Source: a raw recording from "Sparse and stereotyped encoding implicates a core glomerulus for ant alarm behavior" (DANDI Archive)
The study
The authors image odour-evoked calcium signals in the antennal lobe, the brain's first smell centre, of living clonal raider ants (Ooceraea biroi). They ask how alarm pheromones are represented across its glomeruli and how alike this is between individuals. Alarm pheromones, general odorants and a paraffin oil control were given.

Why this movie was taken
It is one of many recordings, from the unilateral alarm pheromone set, and was not picked for what it shows. The ant is a transgenic worker, 98-104 days into adulthood, with GCaMP6s in olfactory sensory neurons (ObirOrco-QF2, 15xQUAS-GCaMP6s), whose axons end in the glomeruli. The alarm pheromone 4-methyl-3-hexanol (12%) was given from 2.3 to 7.3 s. Two-photon imaging of the right antennal lobe; up is lateral, right is anterior, though the picture may be rotated or mirrored. Left: fluorescence, dim planes brightened. Right: rise over the first two volumes, black 0% or less to white +241%; falls are not shown. Each frame is a maximum projection of 8 of 33 planes (35-140 µm deep), so depth is lost. 40 frames, about 1.2 s apart, 0 to 47.18 s; 0.385 µm per pixel. Sideways shifts were corrected; tissue movement or depth drift can still give speckle, patches or bright edges on the right.

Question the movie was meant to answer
Does fluorescence in the antennal lobe change around the odour, and if so where, when and for how long?

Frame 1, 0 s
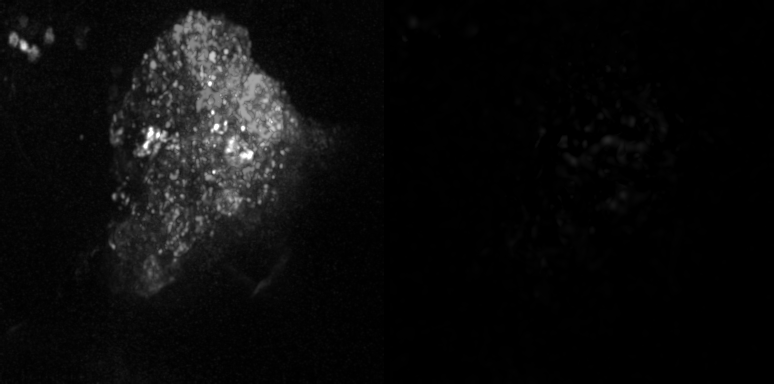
The antennal lobe is resting before the odour arrives, and its sensory axon terminals hold only their baseline calcium. Olfactory sensory neurons in the antenna carry odorant receptors that work with the co-receptor Orco. In insects generally, neurons with the same receptor send their axons to the same glomerulus, a ball of synapses where they contact projection neurons and local interneurons; clonal raider ants have about 500 glomeruli. When an odorant opens the receptor channels, spikes travel to the terminals and calcium enters through voltage-gated channels. GCaMP6s, driven by the Orco promoter, brightens as it binds that calcium, so it reports the input to the lobe rather than the lobe's output.

The experiment asks which glomeruli 4-methyl-3-hexanol, an alarm pheromone, recruits from 2.3 s, and for how long. At rest the lobe stands out as a densely labelled neuropil of fine puncta, with smoother rounded patches that are probably glomeruli and a few very bright clusters. That brightness mixes reporter level, axon density and resting calcium, so it does not mark activity. The rise map shows only faint speckle, as expected because this volume belongs to its own baseline; its weak streaks probably reflect noise or slight movement.

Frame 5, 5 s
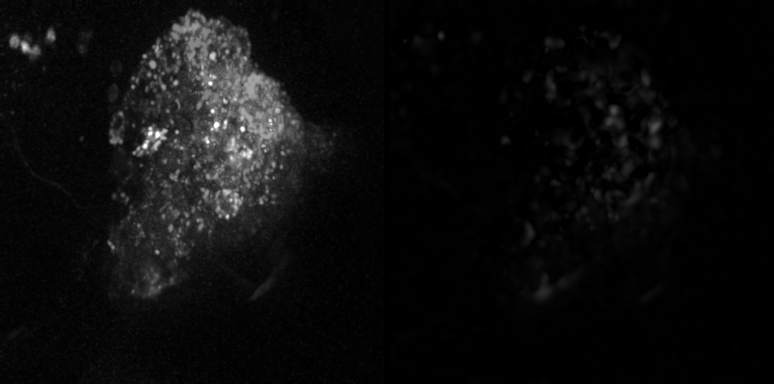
The lobe shows no clear glomerular response yet, about 2.5 s after the odour command began. That is not surprising: in two other ants given this pheromone, the main responding glomerulus also stayed quiet in the volume at 5 s, so the odour has probably not yet reached or recruited the sensory neurons. GCaMP6s itself usually reports strong input within a second, and a driven glomerulus should fill in as a compact, persisting patch. Instead, weak rises are scattered over much of the lobe from about 2 s, and they rearrange between volumes.

Tissue moving in depth probably explains most of this. Labelled bodies outside the lobe also rise briefly, a central bright cluster dims, recovers and dims again, and a fine process beside the lobe becomes visible. Brain movement could come from muscle or haemolymph pumping, and the pheromone need not cause it.

The best candidate for real input is a rounded glomerulus near the lobe's lower margin, whose rim stays sharper from 2 s. In many insects sensory terminals crowd the glomerular rim, so this could be calcium entry, but a shifted plane would look the same. Weak activity elsewhere could be hidden.

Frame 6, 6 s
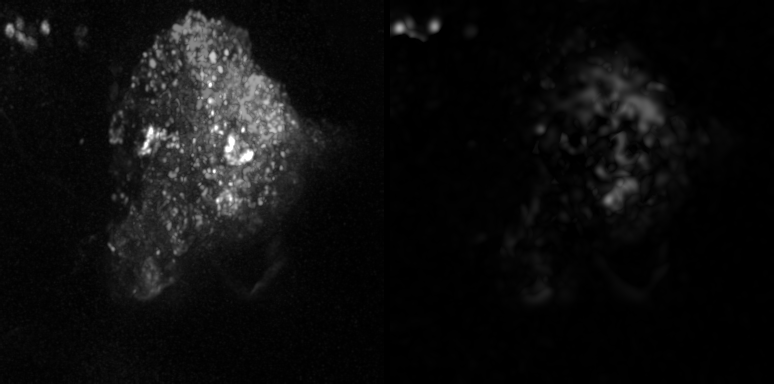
The lobe has probably shifted in depth during this volume, and any pheromone-driven calcium rise is mixed with that movement. Labelled bodies outside the lobe brighten strongly and change arrangement, although they lie outside the glomerular neuropil. The central bright cluster recovers again but barely registers as a rise, so it has returned to about its starting level. Curved rises beside bright structures also fit displacement better than calcium entry.

Even so, the rises are now smoother and broader than the earlier speckle. One patch covers part of the densely labelled neuropil, and a compact one sits just below the central cluster. Sensory terminals there could be taking up calcium in a few neighbouring glomeruli, but a new plane coming into view could do the same. Real input should hold its place in later volumes, then fade some time after the odour ends at 7.3 s. The earlier candidate glomerulus near the lower margin stays weak, which makes a response there less likely.

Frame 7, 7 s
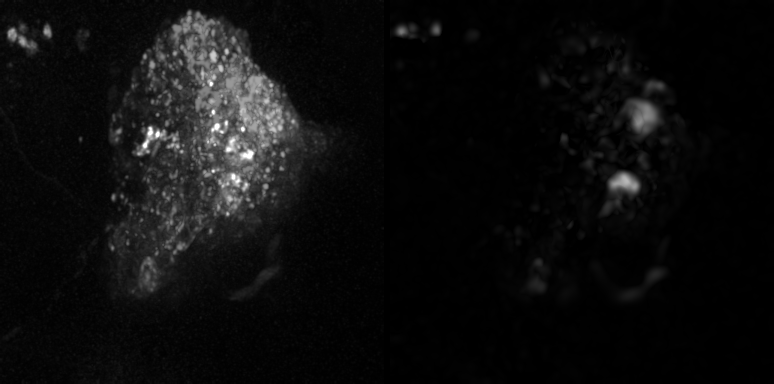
The alarm pheromone now appears to be driving a few glomeruli. A compact, glomerulus-sized rise stands out within the broad patch of the dense neuropil seen at 6 s, and a second has formed below the central cluster, while the diffuse rise across the upper lobe has faded. The upper rise keeps the place of the earlier patch to within about 2 µm. The lower one is centred some 9 µm from the spot seen at 6 s, which now lies in its weak tail, so that spot was at least partly displaced tissue. Strengthening at these two sites while the surroundings dim still makes calcium entry into sensory terminals the likelier cause, probably from neurons sharing one or a few receptors.

Movement has not stopped: labelled bodies outside the lobe and a process beside it still register rises, and it may shape the notch and tail of the lower patch. The delay is probably not just masking by movement, because the main responding glomerulus of two other ants also first brightens at 6 s and clearly at 7 s. Slow odour delivery or recruitment fits better. Most of the lobe shows only speckle, so strong input looks sparse. The odour command is just ending, so the decay should be informative.

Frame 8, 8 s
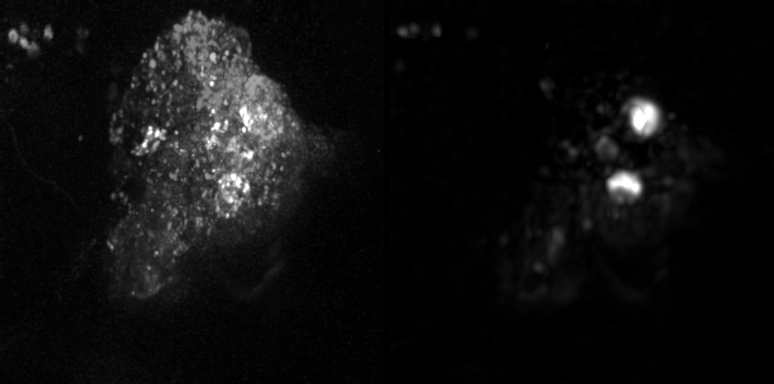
Sensory terminals in two glomeruli are now taking up calcium strongly, so the alarm pheromone response looks real. Both compact rises, about 10 to 12 µm across, stay at their 7 s sites and reach the top of the scale, more than tripling their baseline fluorescence, while rises in the labelled bodies and process outside the lobe weaken. Movement alone would hardly strengthen these two spots so much, although the raw image still shows a shift in depth.

The odour command ended at 7.3 s, yet the signal climbs. Late arrival or lingering of odour, continued firing and slow GCaMP6s kinetics probably all contribute. The upper rise is split by a thin dark seam, perhaps two adjoining glomeruli or a join between projected planes. The lower one is strongest along one side, which could reflect uneven terminals or depth.

The weaker neighbour noted at 7 s has nearly vanished, so it was probably movement. A rounded rise has appeared between the two strong ones, averaging about +40% where the level was near +10% at 7 s, and may be a third, more weakly driven glomerulus. An elongated patch in the lower lobe also begins to rise. Both must persist to count.

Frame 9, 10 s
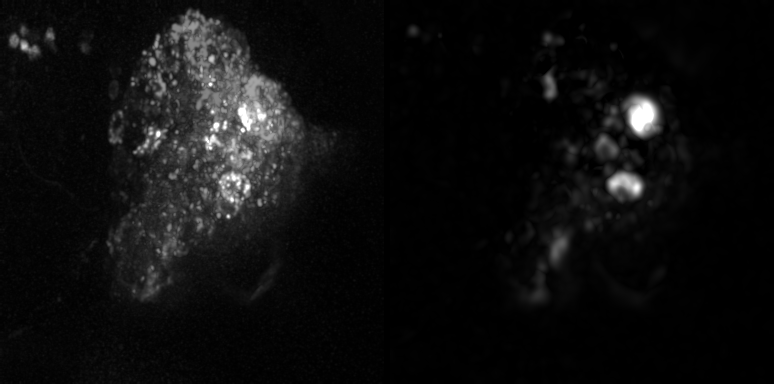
Sensory terminals in the two strongly driven glomeruli still hold high calcium more than 2 s after the odour command ended. The upper rise has filled in, reaches the top of the scale over a larger area, and now shows in the raw fluorescence as a brighter patch. The lower one averages about a fifth less than at 8 s, mostly along the edge that was strongest then. One dimmer volume does not make a decay, and the tissue arrangement has changed again, so a depth shift explains it as well as earlier calcium clearance.

The dark seam in the upper glomerulus has mostly closed, which weakens the idea of two adjoining glomeruli, though clipping may hide it. The rounded rise between the strong ones has strengthened to about +50% with a brighter rim, and a repeat trial of this pheromone in the same ant shows a rounded rise at the matching place. A third, more weakly driven glomerulus is therefore likely. The elongated patch in the lower lobe has also strengthened and has a counterpart in that repeat, so it may be weak input too. Another elongated rise in the upper lobe appeared abruptly and is harder to separate from movement.

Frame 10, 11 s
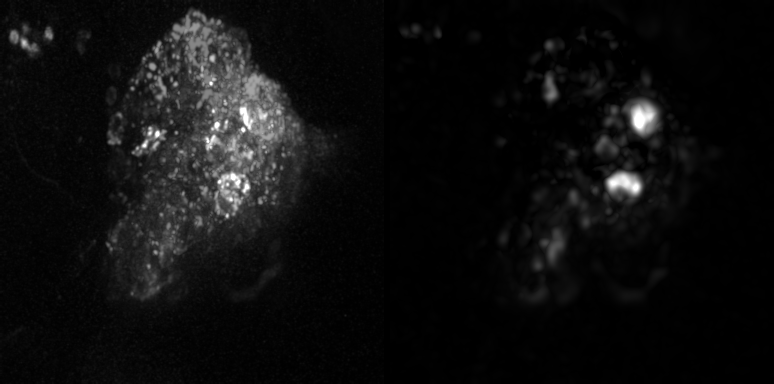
Sensory terminals in both strongly driven glomeruli keep their calcium raised nearly 4 s after the odour command ended, and neither shows an established decay. The upper rise still reaches the top of the scale, but over a smaller core, and a dimmer part has reopened along one side. As odour leaves the antenna and firing slows, pumps and exchangers should remove calcium, and slow GCaMP6s unbinding stretches the visible decay. A single dimmer volume with a changed outline could equally be a depth shift.

The lower glomerulus has instead brightened a little across its upper half while the notch in its lower edge deepened, so its dimming at 10 s was not the start of a steady decline. Displacement could produce these opposite changes, and the labelled bodies and process outside the lobe change again, with more speckle within it.

The third, weaker glomerulus keeps its place and rounded outline, slightly dimmer, which favours modest real input. The elongated patch in the lower lobe also holds almost the same brightness.

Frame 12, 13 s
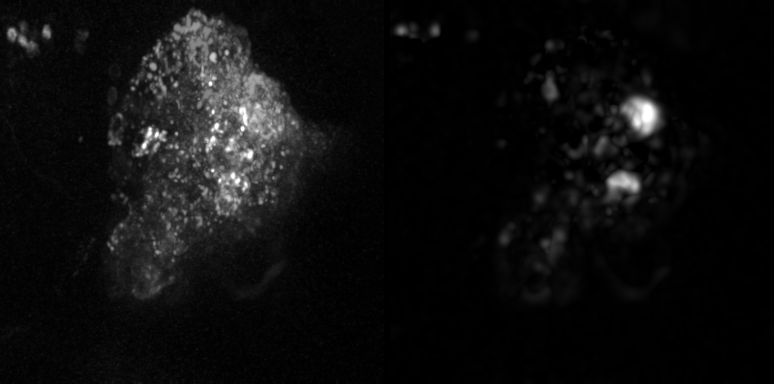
Sensory terminals in both strongly driven glomeruli still hold raised calcium almost 6 s after the odour command ended, so the response clearly outlasts the pulse. The upper one is brighter again than at 11 s and still reaches the top of the scale, but its brightest core has jumped to the opposite side. The lower one held its brightness through 12 s, then dropped by about a third to a duller crescent with its notch opened wide.

Calcium clearance as firing slows probably contributes to the lower glomerulus's drop, but the abruptness points to another depth shift. In the same volume, the ring of bright puncta around the lower glomerulus breaks up into a different arrangement, and the bodies outside the lobe register rises again.

The third, weaker glomerulus kept its rounded shape at 12 s, when it was as bright as at any time so far, and at 13 s its outline is broken while its average rise is still nearly +40%. The break-up is therefore more likely displacement than an end to its input.

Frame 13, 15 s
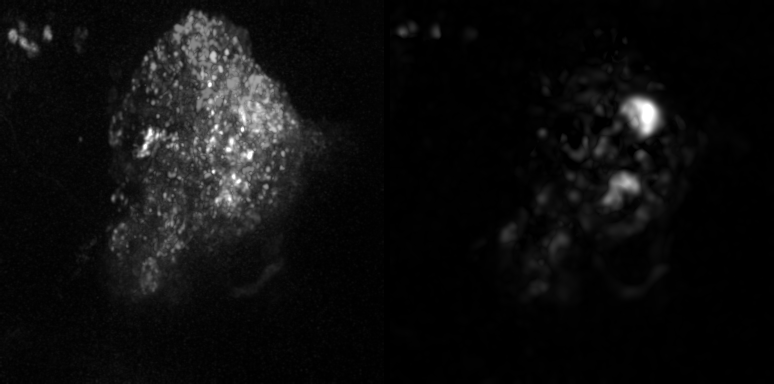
Sensory terminals in the upper glomerulus still hold high calcium more than 7 s after the odour command ended. Its bright core keeps the side it took at 13 s and is now more continuous, reaching the top of the scale, so this input shows no clear decay. Such persistence is long for GCaMP6s unbinding alone; in mouse sensory neurons the indicator decays in about 0.7 s after a spike (PMC5898788). The neurons may keep firing because odour lingers, or calcium released from stores may add to entry, as fly sensory terminals show after 5 s odours (PMC3226658).

The lower glomerulus has dimmed further across its upper crescent, as expected if its terminals are clearing calcium sooner. However, its tail has brightened and lengthened, so part of this is probably tissue displacement: a faint arc has appeared below it, the elongated rise in the upper lobe has vanished in one volume, and the bodies outside the lobe have rearranged. A faster decay there is plausible, not established.

The third glomerulus narrows to a streak, but its average rise has fallen only slightly, so displacement changes its outline more than its calcium.

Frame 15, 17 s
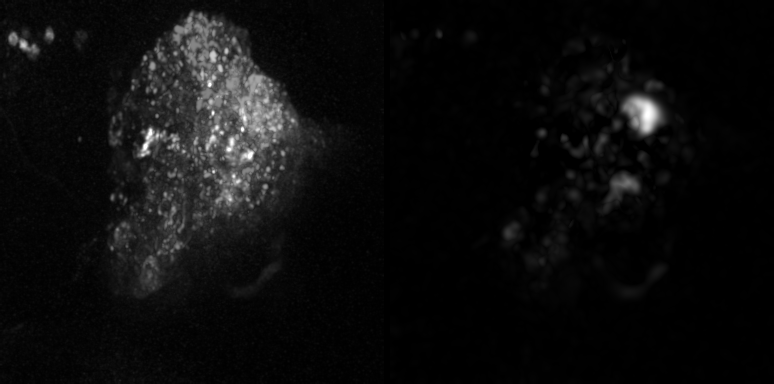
Sensory terminals in the upper glomerulus are probably beginning to lose calcium, almost 10 s after the odour command ended. It still holds the strongest rise in the lobe, but its average is down by about an eighth since 15 s and its brightest core barely reaches the top of the scale. Its firing is probably waning as odour leaves, with calcium extruded faster than it enters.

The lower glomerulus brightened as a compact crescent at 16 s, then lost half its rise by 17 s with its tail back. The rest of the lobe at 17 s closely matches its arrangement at 15 s, so some of the lower level since then may be real clearance. Halving within one volume is too abrupt for that alone, though, since the upper glomerulus hardly changed over the same step and the labelled bodies outside the lobe faded with it.

The third glomerulus regained its rounded patch at 16 s, then became a streak again. Its average rise nevertheless slips smoothly to about +20%, as terminals slowly clearing calcium would, with movement reshaping the outline.

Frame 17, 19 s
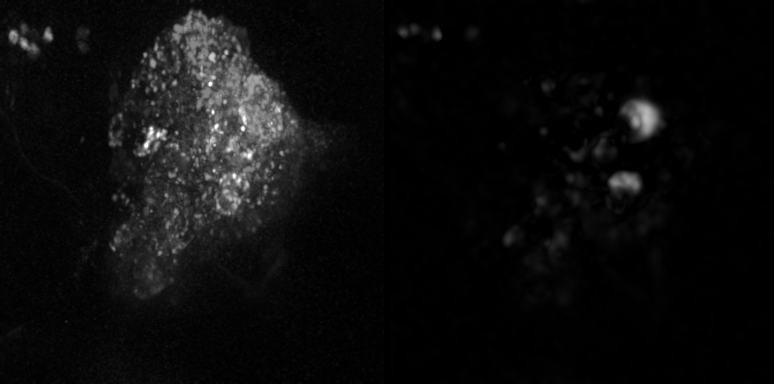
Sensory terminals in the upper glomerulus are now losing calcium more convincingly, about 12 s after the odour command ended. Its rise dims at 18 s while the tissue keeps much the same arrangement, then dims again at 19 s to little more than half its peak and no longer reaches the top of the scale. Its neurons are probably firing less as the last odour leaves, so calcium extrusion outpaces entry. The rise is still the strongest in the lobe, so recovery is far from complete.

The lower glomerulus follows a rougher course. It brightened along with its tail at 18 s, then became a compact crescent at 19 s, still brighter than at 17 s, so the sharp dimming at 17 s was largely positional. It remains well below its 12 s level, which makes net clearance likely. The ring of puncta around it has re-formed and the arc below has nearly gone, so the brain has probably shifted in depth again. The bodies outside the lobe also register rises.

The third glomerulus is again a faint rounded patch, a little under half as strong as at 12 s, in keeping with weak input that is now fading.

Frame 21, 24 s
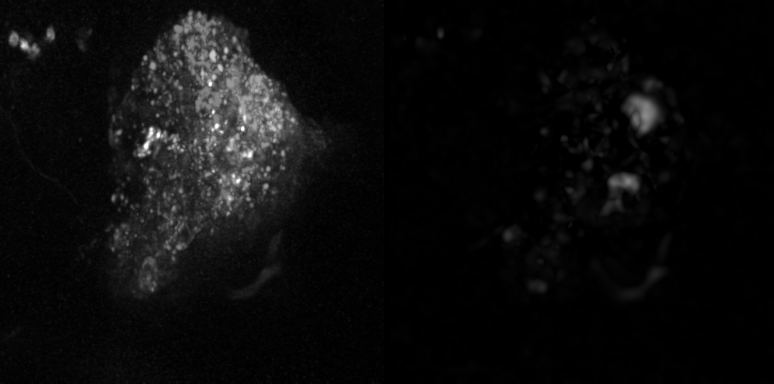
Sensory terminals in both driven glomeruli still hold raised calcium almost 17 s after the odour command ended, and they are losing it slowly. The upper glomerulus is as bright at 22 s as at 19 s and dims clearly at 24 s, to about two fifths of its peak, so its decline is uneven from volume to volume. Firing probably continues at a low rate because some odour remains or the neurons recover slowly, while extrusion gradually lowers calcium. The lower glomerulus brightens at 22 s, thins at 23 s, then regains its tail at 24 s, dimmer than at 19 s and under a third of its peak; net clearance is likely, but its exact course is rough.

The brain is still moving in depth: the process outside the lobe comes and goes, and is strongest at 24 s as the labelled bodies' rises nearly vanish. The sharp-rimmed glomerulus at the lower margin also reappears then, which favours a shifted plane over odour input at 5 s. The third glomerulus has sunk to its level before the response and breaks into fragments, so its weak input appears to have cleared first.

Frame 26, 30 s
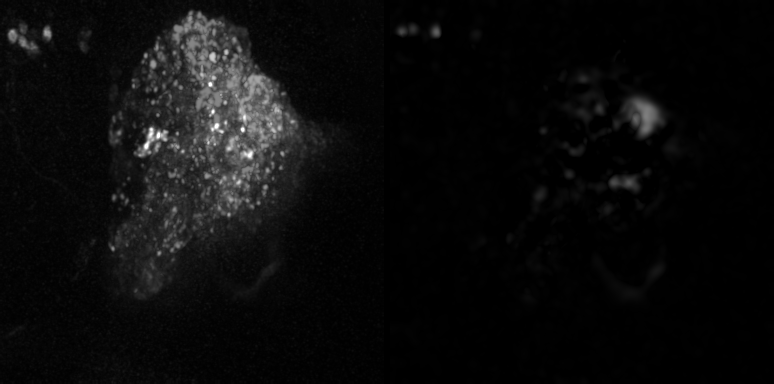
Sensory terminals in the upper glomerulus are clearing calcium only very slowly, while the lower one comes nearer to baseline. Nearly 23 s after the odour command ended, the upper glomerulus averages about +60%, scarcely less than at 24 s, after a slightly brighter volume at 27 s. Its neurons probably still fire at a low rate, or calcium stores still leak, with extrusion only slightly ahead of supply. The lower glomerulus falls further, from a crescent at 25 s to a faint, narrow bar at 30 s with about a seventh of its peak rise. Its tail returns at 29 s, yet the whole shape is dimmer than when the tail showed at 24 s, which makes real clearance more credible. Its input may be weaker or end sooner, although displacement still reshapes it.

The sharp-rimmed glomerulus at the lower margin fades within one volume after 24 s, too abruptly for ordinary GCaMP6s decay, which again favours movement. The bodies and process outside the lobe still register rises. The third glomerulus stays at its level before the response, as expected if its weaker input has ended.

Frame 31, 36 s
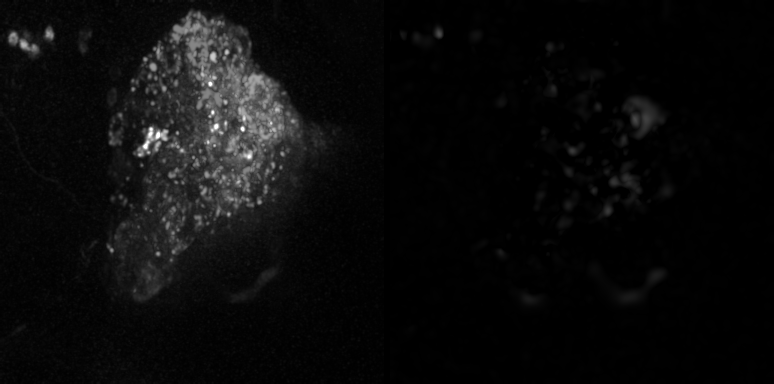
Sensory terminals in the upper glomerulus keep clearing calcium, and nearly 29 s after the odour command ended they have not fully recovered. Its rise slips only a little below its 30 s level through 33 s, then steps down at 34 s and is dimmer and duller at 36 s, when it keeps about a sixth of its peak. Whatever firing remains in its neurons is probably waning, so extrusion slowly wins over entry. The small spot inside a dark ring at its edge fades less than the glomerulus around it, so it may be a displaced bright punctum rather than active terminals.

The lower glomerulus returns as a compact, notched crescent at 34 to 35 s, by 35 s brighter than the 30 s bar but dimmer than most crescents before 28 s. It breaks into fragments at 31, 33 and 36 s, when the process outside the lobe is strong, and is whole when that process fades. Tissue position therefore sets its shape from volume to volume, on top of a slow fall in calcium that has left only a small residual rise. Scattered rises elsewhere show no new glomerular response.

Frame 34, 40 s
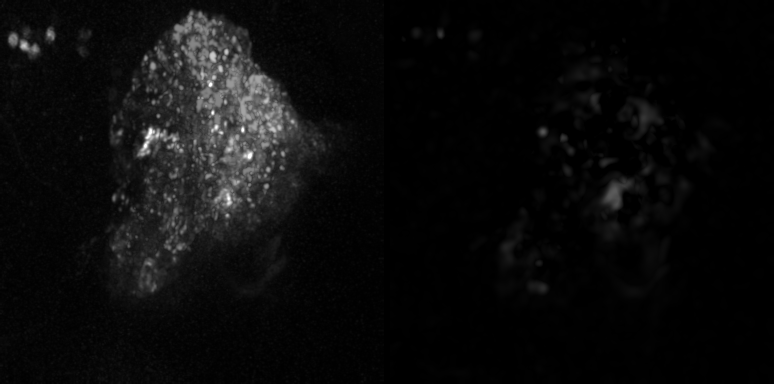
Sensory terminals in the upper glomerulus have cleared most of their calcium, about 33 s after the odour command ended. Its rise weakens modestly through 39 s to about a tenth of its peak, and at 40 s it keeps that average level but becomes a dull, hollowed crescent. Waning firing and continued extrusion explain the slow part, while the change of outline fits a modest shift in depth at 40 s. The main responding glomerulus of two other ants given this pheromone recovers on a similar schedule, so the slow decay is probably not peculiar to this trial. The spot in the dark ring fades in that same volume, as expected of a displaced punctum.

The lower glomerulus partly re-forms as a notched crescent at 38 s, when the process outside the lobe dims, and fragments at 39 s as it returns, which again ties its shape to tissue position. At 40 s a wedge brightens abruptly along its side and tail, where bright puncta also appear in the raw fluorescence. Other parts of the lower lobe change with it, so displacement is likelier than renewed pheromone input; a spontaneous calcium rise cannot be excluded unless the wedge's later course settles it.

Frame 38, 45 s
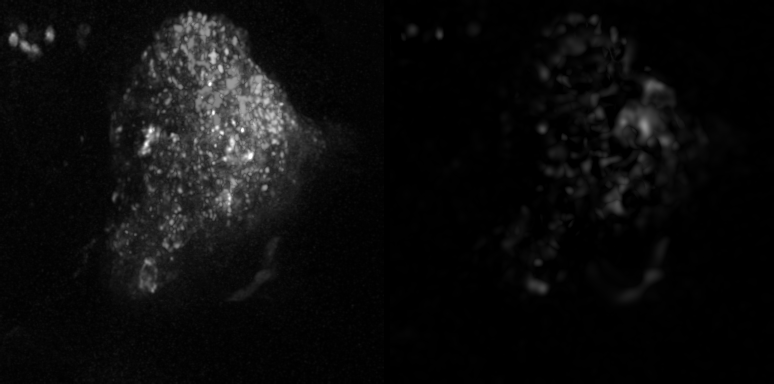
The brain probably shifts sharply in depth at 45 s, so the upper glomerulus's sudden brightening is not good evidence that its sensory neurons have resumed firing. Its terminals still showed a small rise from 41 to 44 s, about 10 to 20% of peak, consistent with nearly completed calcium clearance. Its outline changed from a broken crescent to a fuller ring by 42 s, so the hollow at 40 s was at least partly positional. At 45 s it brightens within one volume, together with an arched patch beside it that had been faint since 41 s. Speckle spreads through the lobe, whose arrangement now resembles the starting tissue less than at any earlier time. A second bright cluster, across the lobe from the driven glomeruli, continues to shrink, and the process outside the lobe stands out strongly. A spontaneous burst in these terminals remains possible, but it would have to persist once the tissue settles.

The wedge beside the lower glomerulus mostly fades by 41 s, partly returns at 42 s and weakens at 44 s. That irregular course favours displacement over a spontaneous calcium rise, leaving any residual pheromone input there unreadable.

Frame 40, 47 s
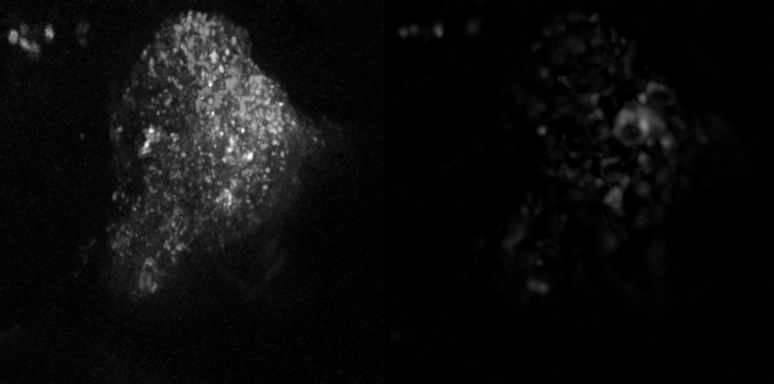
The brain stays displaced as the recording ends, so the bright upper glomerulus almost 40 s after the odour command stopped cannot be read as leftover odour-driven calcium. Terminals that are only clearing calcium cannot brighten, yet its rise climbs further at 46 s and at 47 s is still well above its 41 to 44 s level, as a ring around a dark hole like the ring at 42 s. Speckle is also stronger across the lobe, and the tissue still matches its starting arrangement poorly, which favours a shifted plane. A spontaneous burst remains unproven. The neighbouring arch thins to an outline and the bodies outside the lobe change again. The wedge by the lower glomerulus brightens at 46 s along with the bright puncta there, then dims, which again favours displacement.

Overall, the pheromone most probably drove two glomeruli strongly from about 7 s and a third more weakly from 8 s. The third cleared first and the lower one next, while the upper one took until about 40 s to fall to a tenth of its peak. Movement reshapes all three and hides any weaker responses.

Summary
Olfactory sensory neurons carry odour signals from the antenna to terminals in antennal lobe glomeruli, where spikes let calcium in and GCaMP6s brightens. In insects generally, neurons sharing a receptor converge on one glomerulus, so a compact rise suggests input from one receptor type. The lobe was at baseline at 0 s. The alarm pheromone was commanded from 2.3 to 7.3 s, but until 6 s any response was mixed with movement. By 7 s two glomeruli showed compact rises, and both reached the top of the scale at 8 s, after the command ended. A third, between them, rose to about +50% from 8 s. The upper glomerulus touched the top of the scale until about 17 s, then dimmed slowly to about half its peak at 19 to 21 s, two fifths at 30 s and a tenth at 39 to 41 s, probably as firing waned and terminals extruded calcium. The lower one fell faster, to about a seventh of its peak at 30 s, while changing shape as the brain shifted in depth. The third was back to its earlier level by about 24 s. The upper glomerulus's brightening at 45 to 47 s came with a large shift in the tissue and is probably positional.

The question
Largely answered. Fluorescence does change around the odour, clearly in two places: a glomerulus in the densely labelled upper neuropil and another below the central bright cluster. A third, weaker glomerulus lies between them. A repeat trial of this pheromone in the same ant shows rises at all three matching sites, and a trial with 4-methyl-3-heptanol shows speckle but no sustained compact rise there, so movement alone is an unlikely cause. Onset falls between 6 and 8 s. The upper rise lasts more than 30 s, the lower about 25 s, less exactly because of movement, and the third about 12 to 15 s. An elongated patch in the lower lobe, which rises from 8 s and fades over about 15 s, may be a further weak response. Other weak responses remain unproven, and decreases cannot be seen. Without a paraffin oil trial, or proof that the heptanol arrived, pheromone specificity is not established.

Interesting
First, the upper glomerulus stays raised for over 30 s after the command ends, longer than GCaMP6s unbinding should explain. In two other ants the main responding glomerulus likewise needs until about 22 s to fall to half, so this is not a quirk of one trial. Lingering odour, prolonged receptor activation (known for some fly odorants, PMC4735300) or calcium release from stores (seen in fly sensory terminals after 5 s odours, PMC3226658) could cause it. I am confident of the slow recovery, but not of the cause. Measuring odour at the antenna with a photoionization detector, while recording antennal spikes, would separate delivery from neural persistence.

Second, the three glomeruli recover at different rates, the weakest first and the upper last. Up to about 22 s the repeat trial shows the same order, before the tissue shifts. Their neurons could differ in sensitivity, so that weaker inputs drop out sooner as odour thins, or local interneurons could inhibit some terminals more. Confidence in the order is moderate, because of movement. Motion-corrected volumes over several concentrations, with and without GABA receptor blockers, would test this.

Third, clear rises appear only some 4 to 5 s after the odour command. Two other ants given this pheromone start at 6 s too, so masking by movement is not the main reason. Another ant given 48% 3-hexanone responds by about 5 s, so odour identity or concentration may add to a delivery delay; slow recruitment is a guess. Repeated trials aligned to measured odour arrival, with paraffin oil controls, would decide.

